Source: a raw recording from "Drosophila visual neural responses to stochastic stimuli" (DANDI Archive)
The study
The authors image neurons of the motion-detection circuit in the optic lobe of living fruit flies during visual stimulation, and alter ion channel expression in single cell types to ask how the timing of excitatory and inhibitory inputs sets the speed tuning of motion detection.

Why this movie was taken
It is one of many recordings collected to measure the response dynamics of single cell types. This one is a female control fly (Mi1_GC6f, no manipulation listed). Mi1 neurons, excitatory medulla inputs to the direction-selective T4 cells, carry GCaMP6f, which brightens as calcium rises. One two-photon fluorescence panel (930 nm excitation). The clip runs 0 to 59.69 s in 195 frames, each the average of 4 raw frames (about 0.31 s), timed at the stated 13 Hz; the file's series header says 3 Hz, taken to be an error. What was shown to the fly during this clip is not stored. Horizontal stripes or uniform flicker are probably stray stimulus light. The stored frames appear already motion-corrected, so black margins and jumps can occur; 127 raw frames with large shifts were moved back. Lightly smoothed, fixed contrast, enlarged 2x; scale not recorded, orientation may be rotated or mirrored. It is an unselected excerpt and may be uneventful.

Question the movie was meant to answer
How does calcium in Mi1 neurons of a control fly change over time during a visual stimulation session?

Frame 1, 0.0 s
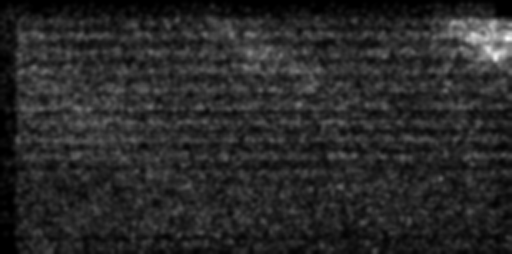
Mi1 neurons are columnar cells of the fly's medulla, one per visual column, so together they carry a map of the visual scene. From other work, each has a cell body in the medulla's outer rind and a neurite that runs down the column, with arbors mainly in layers M1, M5 and M9-M10. Photoreceptor signals reach it largely through L1, whose glutamate inhibits Mi1 through chloride channels. Brightening reduces L1's release, so Mi1 depolarizes, calcium enters, and it releases acetylcholine onto T4 dendrites in M10. T4 compares this excitation with differently timed inputs from neighbouring columns, so the speed of Mi1's rise and decay helps set motion tuning. This control fly should show the unaltered dynamics.

At the start, GCaMP6f stands out in one cluster at the tissue edge, where bright patches and small ring-like profiles suggest neurites or perhaps cell bodies with dark nuclei. A fainter oblique band may be another Mi1 layer, but most of the field is near background. One frame cannot separate high calcium from dense indicator, so resting or active remains open. The stripes crossing all tissue are probably stray stimulus light, hinting that a stimulus was on, and are not Mi1 activity.

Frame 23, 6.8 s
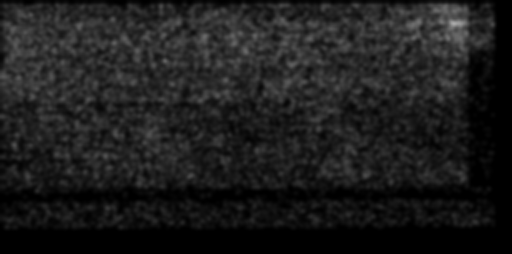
Mi1 calcium probably sags and then climbs before the neurites drop out of measurement at 6.8 s. The GCaMP6f cluster at the tissue edge loses about a third of its signal, relative to tissue on the same level, over the first 3.7 s while the fine stripes persist. The stripes end near 4.2 s and broad, shifting bands of probable stray light replace them. From 4.6 s the cluster brightens, and by 6.2 s it is well above its starting level. A change in the stimulus that depolarizes Mi1 would fit, but what the fly saw is unknown.

The losses at 5.2 and 6.8 s are failures of sampling, not falls in calcium. Each lasts a single 0.31 s frame, and the tissue beside the cluster darkens too, as expected when few of the averaged raw frames cover that edge. Brain movement or a misjudged correction could cause this, and these frames do not separate them.

The oblique band is weak but reappears in mid-tissue around 4.6 and 6.2 to 6.5 s, so a second Mi1 layer remains likely.

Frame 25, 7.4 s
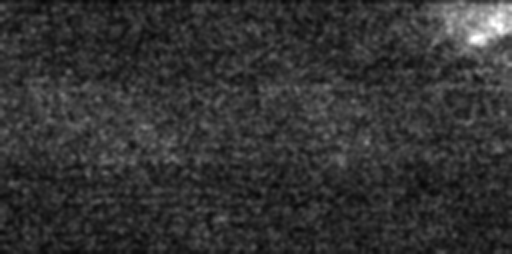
The Mi1 neurites at the tissue edge are back in view, so their loss at 6.8 s was a gap in sampling rather than a fall in calcium. The GCaMP6f cluster reappears in the very next frame, at 7.1 s, once the field is complete again, and in its former place.

Between 7.1 and 7.4 s it gains about two fifths relative to tissue on the same level, and sharpens from a diffuse patch with one rounded spot into two brighter, compact foci. These may be swollen neurites or arbor pieces, where indicator and calcium channels could be concentrated. GCaMP6f can rise within about 0.1 s, so a real Mi1 depolarization would fit this speed. However, the preceding frames needed large corrections, so better alignment of the averaged raw frames, or a small depth shift, could also sharpen the foci.

No clear response appears elsewhere in these single frames: the faint mid-tissue patches barely exceed noise, and the shifting broad bands are probably stray light.

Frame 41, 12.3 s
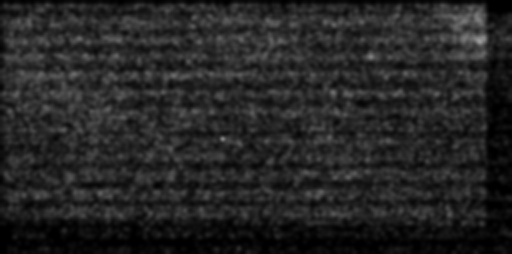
The Mi1 neurites lose about half of their GCaMP6f signal over this interval, and calcium is probably falling. The cluster is bright to about 9.8 s, with two foci joining into an oblique ridge, then declines smoothly and levels off by 11.4 s. The field is complete through the fall, a dimmer version of the same ridge stays in place, and both foci and the halo around them fade by similar proportions, which favours calcium over a loss of focus.

The stripes return near 9.2 s, shortly before the decline, and they also accompanied the sag in the first four seconds. The stimulus may therefore switch at that moment from driving Mi1 to a condition that lets it settle. In other work Mi1 calcium rises at a step of light and decays to a plateau within 2 s (PMC6845231), a similar pace. What the stripes mean for the fly is a guess.

At 8.3 s, and again at 12.3 s, part of the field is lost to a correction jump, yet the inner focus sits in its usual place. Such jumps are therefore probably errors of alignment more than movements of the brain. The dimness at 12.3 s is exaggerated by clipping.

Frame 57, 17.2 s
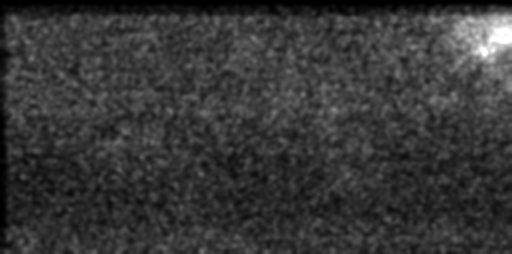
The Mi1 neurites stay near their low level while the stripes last, then regain strong GCaMP6f signal, so calcium probably rises after the stripes end. The cluster gains only slightly from 13.2 to 13.8 s, when the oblique ridge briefly looks crisp. The stripes end near 14.2 s and broad bands of stray light take over. At 15.1 s the signal is still modest, and by 17.2 s it has nearly doubled, with one intense, larger focus beside a compact one and a faint thin line leading away that may be a neurite.

The dips from 15.7 to 16.6 s coincide with clipped edges and cannot be read as calcium falling, so the moment of the rise is hidden. Mi1 typically responds to brightening within a fraction of a second, but repeated stimuli during the hidden interval could have built up this signal. A return to better alignment contributes to the sharper detail, although it would not by itself double the brightness of the whole cluster.

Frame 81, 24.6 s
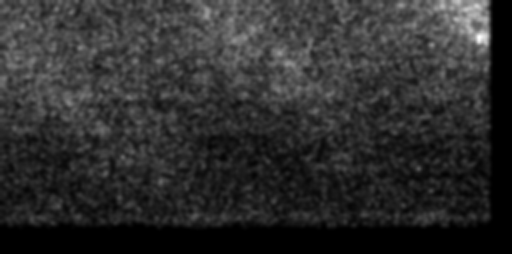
The Mi1 neurites stay bright while the broad bands last and then lose GCaMP6f signal gradually once the stripes return, so calcium is probably falling as it did after 9.2 s. The cluster is strong from 17.5 to 19.7 s, with sharp foci. The stripes return from about 19.1 s, and over the next three to four seconds the signal falls by roughly a third, from a crisp oblique ridge at 20.9 s to a diffuse one by 23.4 s. The field is complete at those times, so clipping does not explain the decline. GCaMP6f typically decays within several hundred milliseconds, so a fall this slow suggests waning drive or slow clearance in Mi1 rather than the tail of one brief response. Some blurring at the end leaves depth drift as a contributor.

This fall is shallower than the earlier one. By 24.3 s the stripes have gone and light floods the tissue. At 24.6 s a large correction cuts off part of the cluster, but its compact focus lies in its usual place, so recovery cannot be judged there.

An oblique series of faint mid-tissue patches also stands out in that added light. It is probably another Mi1 arbor layer, though no separate response can be read from one frame.

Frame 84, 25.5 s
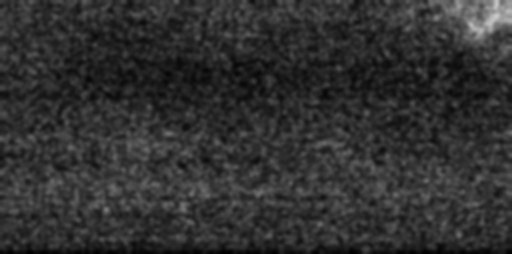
The Mi1 neurites show little clear change in calcium over this half second. Once the field is nearly complete at 24.9 s, the GCaMP6f cluster is a faint oblique line. It looks thicker at 25.2 s and forked by 25.5 s, perhaps where neurites branch or cross, but relative to tissue on the same level it gains less than a fifth.

Most of the apparent brightening comes with a band of stray light: a dark band crosses the cluster's level at 24.9 s, and the background there is lighter by 25.5 s. Calcium therefore probably remains near the low level reached under the stripes, more than a second after they ended. The compact focus seen at 24.6 s belongs to the inner end of this same ridge, made conspicuous by added light and by the clipping of its neighbour.

The mid-tissue patches fade with the light, so they say nothing here about the activity of another Mi1 layer.

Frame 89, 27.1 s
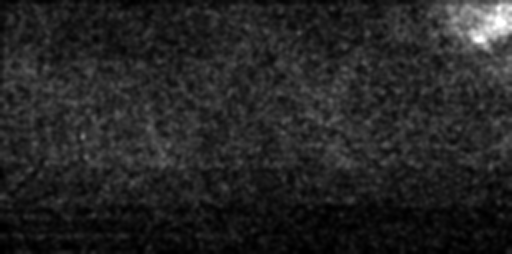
The Mi1 neurites brighten sharply and then start to fade within about a second, the best candidate so far for a brief calcium transient. GCaMP6f outlines a thin oblique ridge at 26.2 s. By 26.5 s the ridge has swollen into an intense mass about half as strong again, relative to tissue on the same level. It is broadest at 26.8 s, then splits into two foci on a dimmer cluster at 27.1 s. A depolarization that opens calcium channels, followed by calcium clearance, would fit this fast rise and start of decay.

Stray light lifts the tissue around the cluster at 26.5 and 26.8 s, but cannot explain everything: the gain remains when that light is allowed for, and the neurites are brighter at 27.1 s than at 25.8 s against similarly dark surroundings. If that light marks a brighter stimulus, an ON response is possible, though the timing is unproven. The cluster also shifts and changes shape, so a depth shift or imperfect alignment may add to the change.

A faint oblique streak shows in mid-tissue at 26.8 s and again, more weakly, at 27.1 s. It is probably a dim arbor rather than noise, but shows no separate response.

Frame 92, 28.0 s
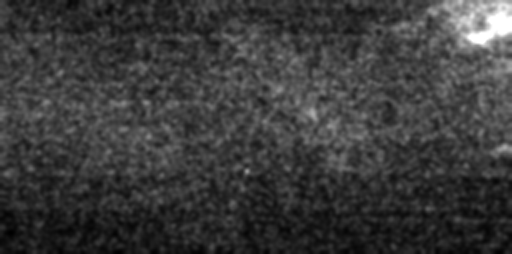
The Mi1 neurites brighten again, step by step over about 0.9 s, as would happen if renewed or continuing depolarization were adding calcium. The two foci stay nearly in place from 27.1 to 27.4 s, intensify at 27.7 s, and by 28.0 s join into a ridge bright enough to saturate the display, hiding its true peak. The fade at 27.1 s therefore did not lead to a full decay, which weakens the idea of a single brief transient. The steadier shape makes calcium plausible, and the rise in background is too small to account for the gain.

A small patch farther along the tissue edge stands out at 27.7 and 28.0 s. It is a fixed feature, already present in this place earlier though usually too weak to see in one frame, so its appearance need not mean that another Mi1 neurite has become active.

The faint oblique mid-tissue streak recurs in place across these frames. It is probably a dim arbor, but shows no clear separate response.

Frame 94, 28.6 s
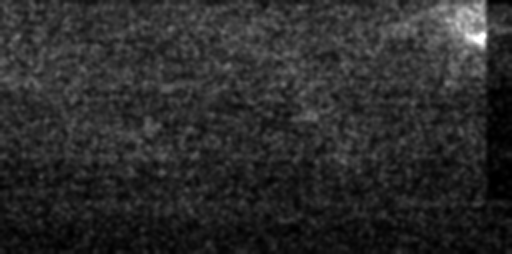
The Mi1 neurites dip for one frame after their peak at 28.0 s, and calcium probably stays raised, though the dip cannot be read with confidence. At 28.3 s the GCaMP6f ridge loses about a fifth of its signal relative to tissue on the same level, and sits slightly displaced. Its fine detail is no more blurred in proportion to its brightness, so a slip out of focus is not required. A short fall in calcium, a small movement, or misaligned raw frames in the average would all fit. The small patch and the mid-tissue streak are lost at the same time, but the background also darkens, and such faint structures easily sink below the noise.

By 28.6 s the inner end of the ridge is a sharp, bright focus again, in its 28.0 s position, and a faint mid-tissue spot returns near the old streak. A large correction jump cuts off the rest of the ridge and the site of the small patch. Since the focus has not moved, that jump probably reflects a misjudged correction rather than a real displacement of the brain.

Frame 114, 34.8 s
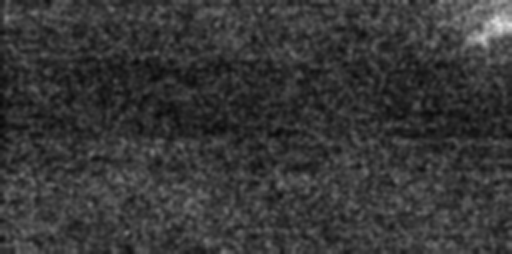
The Mi1 neurites lose more than half of their strong GCaMP6f signal over about three seconds, stay low, and only begin to recover once the stripes have gone, so calcium has probably fallen from a sustained high level. The whole ridge is intensely bright at 28.9 to 29.5 s. By 30.8 s it is dimmer, with crisp foci, so blur does not explain the first loss. It is down to its floor by about 32 s and stays there through 33.8 s, keeping the same place and oblique layout. The slight brightening at 34.8 s is mostly added background light.

The stripes run from about 29.2 to 34.2 s. This is the fourth stripe period, each lasting about five seconds and starting about ten seconds after the last, and each has accompanied a fall in the Mi1 signal. That regularity makes a repeating stimulus the likely cause: Mi1 is high under the shifting bands and settles under the stripes. The average stray light is much the same in both, but it fluctuates far more under the bands, so the stripes may mark steady light and the bands a varying stimulus. That interpretation is a guess.

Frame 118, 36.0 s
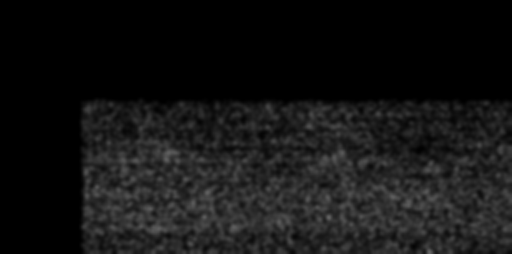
The Mi1 neurites recover after the stripes end, and then drop out of measurement, so their calcium level at 36.0 s is unknown. Between 34.8 and 35.1 s the GCaMP6f ridge swells into a broader, brighter mass, gaining about two thirds relative to tissue on the same level, so added stray light does not explain it. Renewed depolarization admitting calcium would fit this pace, about a second after the stripes ended, but the wider halo could also be more arbor coming into focus. At 35.4 s two foci stand out in a somewhat dimmer, diffuse cluster.

The near-disappearance at 35.7 s coincides with darkened margins, as expected when only some of the averaged raw frames cover that site. By 36.0 s a large correction jump leaves it wholly empty. The cause may be brain movement, or an alignment misled by the shifting bands of light in such sparse tissue; most of the large jumps so far have come while those bands were present. The remaining mid-tissue shows no clear Mi1 response.

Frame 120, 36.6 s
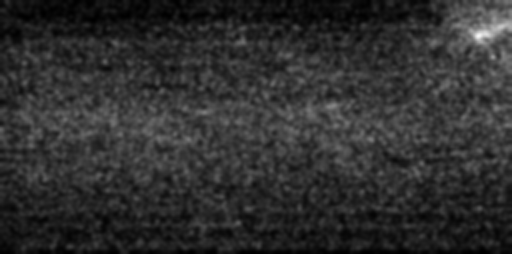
The Mi1 neurites return to view with substantial GCaMP6f signal, so calcium was not lastingly lost during the gap, although a brief change within it would have gone unseen. By 36.3 s the cluster reappears, with its inner focus in the usual place, even though part of the field is still empty. A brain that had really been displaced as far as the empty margin implies would not lie there, so the jump is better explained by a misjudged correction. The larger jump at 36.0 s cannot be checked, because it removed the cluster entirely.

By 36.6 s, one neurite focus is sharper, with an oblique arm leading from it, and the signal is about as strong as at 35.1 s. Clipping has ended, so this sharpening does not establish new calcium entry. A dark band crosses the tissue beside the cluster, yet its hazy surround persists, so that haze is probably fluorescence from out-of-focus Mi1 arbor rather than stray light. The faint mid-tissue brightening follows broad bands, so it gives no clear sign of another Mi1 layer responding.

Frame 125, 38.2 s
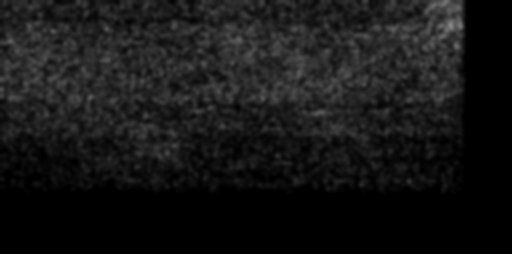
The Mi1 neurites hold a fairly steady GCaMP6f signal from 36.6 to 37.8 s and are then lost from view, so calcium probably stays raised without clear pulses. One inner focus does change: it is bright at 36.9 s, about a third weaker at 37.2 and 37.5 s, and intense again at 37.8 s, in the same place both times. The outer part of the ridge stays level at 37.2 and 37.5 s, and the cluster as a whole differs little between these times. A calcium pulse confined to one compartment is possible, but both bright moments coincide with clipped edges, when the average contains a different mix of raw frames, and with a band of probable stray light. Sharper alignment could therefore produce them.

The focus stays put through these corrections, which again suggests that the brain has moved much less than the margins imply.

By 38.2 s a large jump removes the focus's site. The remaining fringe is dimmer, but that cannot establish calcium decay in the neurite.

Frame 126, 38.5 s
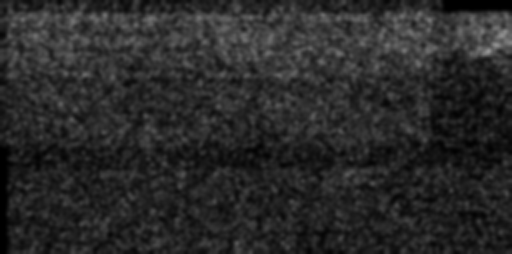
The Mi1 neurites come partly back into view within about 0.3 s of the large jump, so their disappearance at 38.2 s was again a loss of sampling, not evidence that calcium had collapsed. GCaMP6f now shows a short oblique ridge with small, modest foci near the tissue edge, much weaker than the intense focus at 37.8 s. Calcium may have fallen in between, since GCaMP6f can decay substantially in that time, but the drop cannot be measured: the stepped dark margins and the darker block beneath the ridge show that fewer of the averaged raw frames cover this site, which would dim it and trim its shape.

A band of probable stray light brightens the tissue at the cluster's level and well away from it, so some of the haze around the ridge is not Mi1 signal. The mid-tissue shows no clear Mi1 response.

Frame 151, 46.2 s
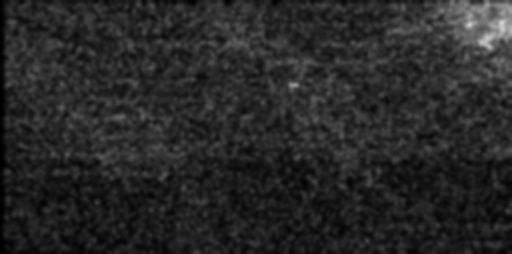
The Mi1 neurites go through another fall and recovery, probably of calcium. Their GCaMP6f signal is strong from 38.8 to 39.4 s, confirming that the dimness at 38.5 s was lost sampling. The stripes return at about 39.2 s and the signal falls by half over the next two seconds, reaching its floor by about 41.2 s and holding it until the stripes end near 44.1 s. The field is complete during the fall, and the cluster keeps its place. Both its foci and its halo fade together, so calcium is a better explanation than focus.

At 44.3 s the cluster nearly vanishes for one frame, but stepped margins mark this as lost sampling. It is broad and bright by 44.9 s, less than a second after the stripes end, then modest and variable to 46.2 s, with another clipped frame at 45.5 s.

This is the fifth stripe period, again about ten seconds after the last, and it again begins with the neurites bright and ends with them dim. The case for a repeating stimulus that alternately drives and releases Mi1 is now strong. A small mid-tissue spot at 46.2 s lies near the faint oblique band, but one frame cannot separate it from noise.

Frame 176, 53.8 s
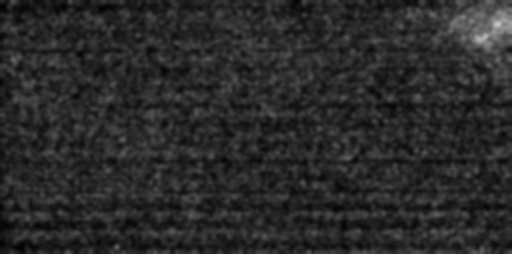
The Mi1 neurites hold a high level for about two and a half seconds and then decline under the next stripes, probably because calcium stays raised while the varying stimulus lasts and falls after it stops. From 46.8 to 48.0 s GCaMP6f marks an intense oblique ridge, well above tissue on the same level. It is softer at 48.3 and 48.6 s, but strong again at 48.9 and 49.2 s, so that dip is not the start of the decline.

The stripes return at about 49.2 s, once more ten seconds after the last. Only then does the signal fall steadily, by nearly half, reaching its floor by about 52.6 s and staying near it to 53.8 s. The stripes weaken at times but last until about 53.8 s. The field stays essentially complete and the same oblique layout persists, which favours calcium over clipping or blur.

The order is the same as in the earlier cycles: bright at stripe onset, dim within about three seconds, and no recovery while the stripes last. The mid-tissue spot of 46.2 s is not seen again in the same place, so it was probably noise.

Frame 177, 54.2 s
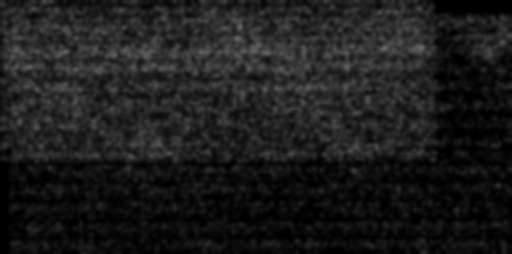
The Mi1 neurites almost disappear from measurement, and this says little about their calcium. The GCaMP6f foci of 53.8 s dim to a faint patch and a small spot within about 0.3 s. The tissue beneath them also falls to about a quarter of the brightness farther in, inside a strip at the tissue edge that probably only one of the four averaged raw frames covers. Allowing for that, the neurites may be no dimmer than before.

The stepped margins imply corrections of very different size and opposite direction within this one average. A brain moving so far both ways in 0.3 s is unlikely, so some raw frames were probably misaligned. The stripes end at this moment and broad bands of light take over, which could mislead an alignment that has little fixed tissue to hold on to.

The faint spots at a similar level farther into the tissue lie along bands of probable stray light, so they give no clear sign of another Mi1 arbor responding.

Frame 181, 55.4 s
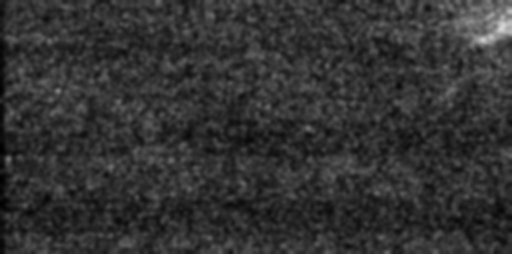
The Mi1 neurites come back into view with GCaMP6f signal close to the low level they held before the gap, so calcium has probably not yet risen. They are almost unreadable through 54.5 s, but by 54.8 s, with the field complete, a modest focus and arm are back near their old place. This confirms that the loss was one of sampling. The cluster breaks into small foci at 55.1 s, then becomes a sharper oblique ridge at 55.4 s. That ridge looks brighter, but the background at its level lightens by a similar amount, and above it the cluster as a whole only matches 53.8 s.

The stripes have ended by about 54.1 s. The neurites therefore stay low for at least a second into the new period of shifting bands, as they did after the stripes that ended near 24 s. A lag of this length suggests that Mi1 waits for a particular stimulus, rather than responding to the stripes ending.

A faint streak parallel to the ridge shows deeper in the tissue at 55.4 s. It is probably another Mi1 neurite, but one frame cannot establish a response.

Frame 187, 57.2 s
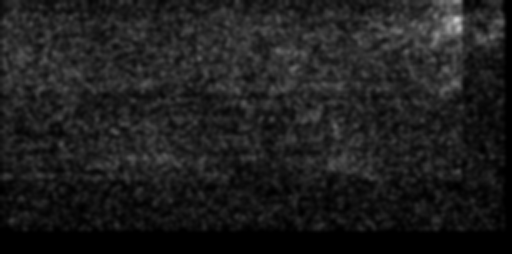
The Mi1 neurites now rise clearly to a strong peak, so calcium is probably elevated again. Their GCaMP6f ridge is bright at 55.7 s despite darkening tissue nearby, slightly dimmer at 56.0 s, then swells into an intense mass at 56.3 s, more than twice its 55.4 s level relative to tissue on the same level. Two sharp foci remain at 56.6 s, and the cluster is dimmer at 56.9 s. Renewed calcium entry followed by clearance would fit this rise and fall within about a second. The rise begins some one and a half seconds after the stripes ended, so it keeps its place in the ten-second cycle.

At 57.2 s the neurites are only partly sampled. The bright piece that is cut off sharply is the inner arm of the cluster, in its usual place, and the faint remnant beside it is the usual focus seen in fewer of the averaged raw frames. The arm is still bright, so calcium may remain raised, but decay cannot be judged here.

The deeper streak recurs as faint patches through 56.6 s, so it is probably a real neurite, but shows no separate response.

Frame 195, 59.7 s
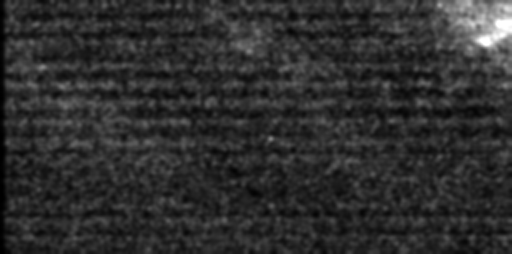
The Mi1 neurites probably still hold raised calcium as the recording ends, carrying on the high phase that began near 55.7 s. GCaMP6f marks a bright focus by 57.5 s and an intense forked ridge at 58.2 s. It shrinks to one sharp focus at 58.5 s and is dim at 58.8 s, but shifting margins and a darker background make calcium decay unsafe to infer. With the field almost complete, the ridge is strong again at 59.4 s and 59.7 s.

In most of these frames the inner focus lies close to its usual place although large corrections have been undone. The brain has therefore probably stayed nearly still, and the jumps reflect misjudged alignment under the shifting light.

The stripes return by about 59.2 s, keeping their ten-second rhythm, with the neurites bright at stripe onset as in every readable cycle before. This fits repeating stimulation in which Mi1 calcium is high under the shifting bands and falls once the stripes begin. The movie ends before that fall could be seen. Without the stimulus record, the cause of the cycle and Mi1's response latency cannot be established. No clear response of a second layer can be read from these frames alone.

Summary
Mi1 neurons relay brightening from L1 to T4: light reduces L1's inhibitory glutamate release, so Mi1 depolarizes, calcium enters and acetylcholine release excites T4. That chain is known from other work, which finds that GABA receptors contribute too (PMC6845231); this movie shows only Mi1's GCaMP6f signal, mostly in one group of neurites at the tissue edge. Their signal follows a ten-second cycle. Fine stripes of probable stray light last about five seconds (0 to 4, 9 to 14, 19 to 24, 29 to 34, 39 to 44, 49 to 54 and from 59 s) and alternate with five seconds of broad, shifting bands. The neurites are bright as the stripes begin, fall to about half within three seconds, stay low until the stripes end, and rise again under the bands. Foci and halo fall together, in place, with the field complete, so calcium is the best explanation. A fainter oblique band of Mi1 arbor in mid-tissue follows the same cycle weakly once cycles are averaged. The brief losses at 5.2, 6.8, 36.0, 38.2, 44.3 and 54.2 s are failures of sampling.

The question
Largely answered for slow changes. Averaged over the cycles and measured against tissue on the same level, Mi1 calcium signal falls by half after stripe onset with a time constant of about 1.3 s, levels off by about three seconds, and first rises 0.4 to 1.7 s after the stripes end where the frames are readable. The clearest falls are from 29.2 to 32, 39.2 to 41.2 and 49.2 to 52.6 s; the one after 19 s is shallower. Within the band periods there are faster rises, at 26.5, 28.0 and 56.3 s, that could be single transients. The movie cannot give response polarity, true latency or fast decay time: the stimulus is not stored, averaging limits timing to 0.31 s, and alignment is poor during the bands.

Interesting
First, stray light has much the same average in both halves of the cycle but varies about three times more under the bands. Mi1 may therefore be driven by changing light and settle under steady light, as expected of a rectified ON response; in other work Mi1 calcium also decays to a plateau within 2 s of a light step (PMC6845231). Confidence in the cycle is high, in this reading moderate. Aligning the signal to the stimulus record would test it.

Second, the cycle belongs to particular neurites. It is strong at the tissue edge and weak in the mid-tissue band, and another recording of this fly, with the same alternation of stripes and bands, shows no such change in its beaded neurites. That argues against an artefact of the light, and suggests that only some columns or compartments were driven. Confidence is moderate. Mapping receptive fields and layers would separate those.

Third, large correction jumps occur almost only under the bands: 20 of 99 frames there lose more than 5% of the field, against 1 of 96 under the stripes. The neurites usually lie in their normal place once such shifts are undone. The light probably misleads the alignment, so these jumps are poor evidence of brain movement or arousal. Confidence is moderate. Filming the fly, or aligning on a red structural marker, would test it.

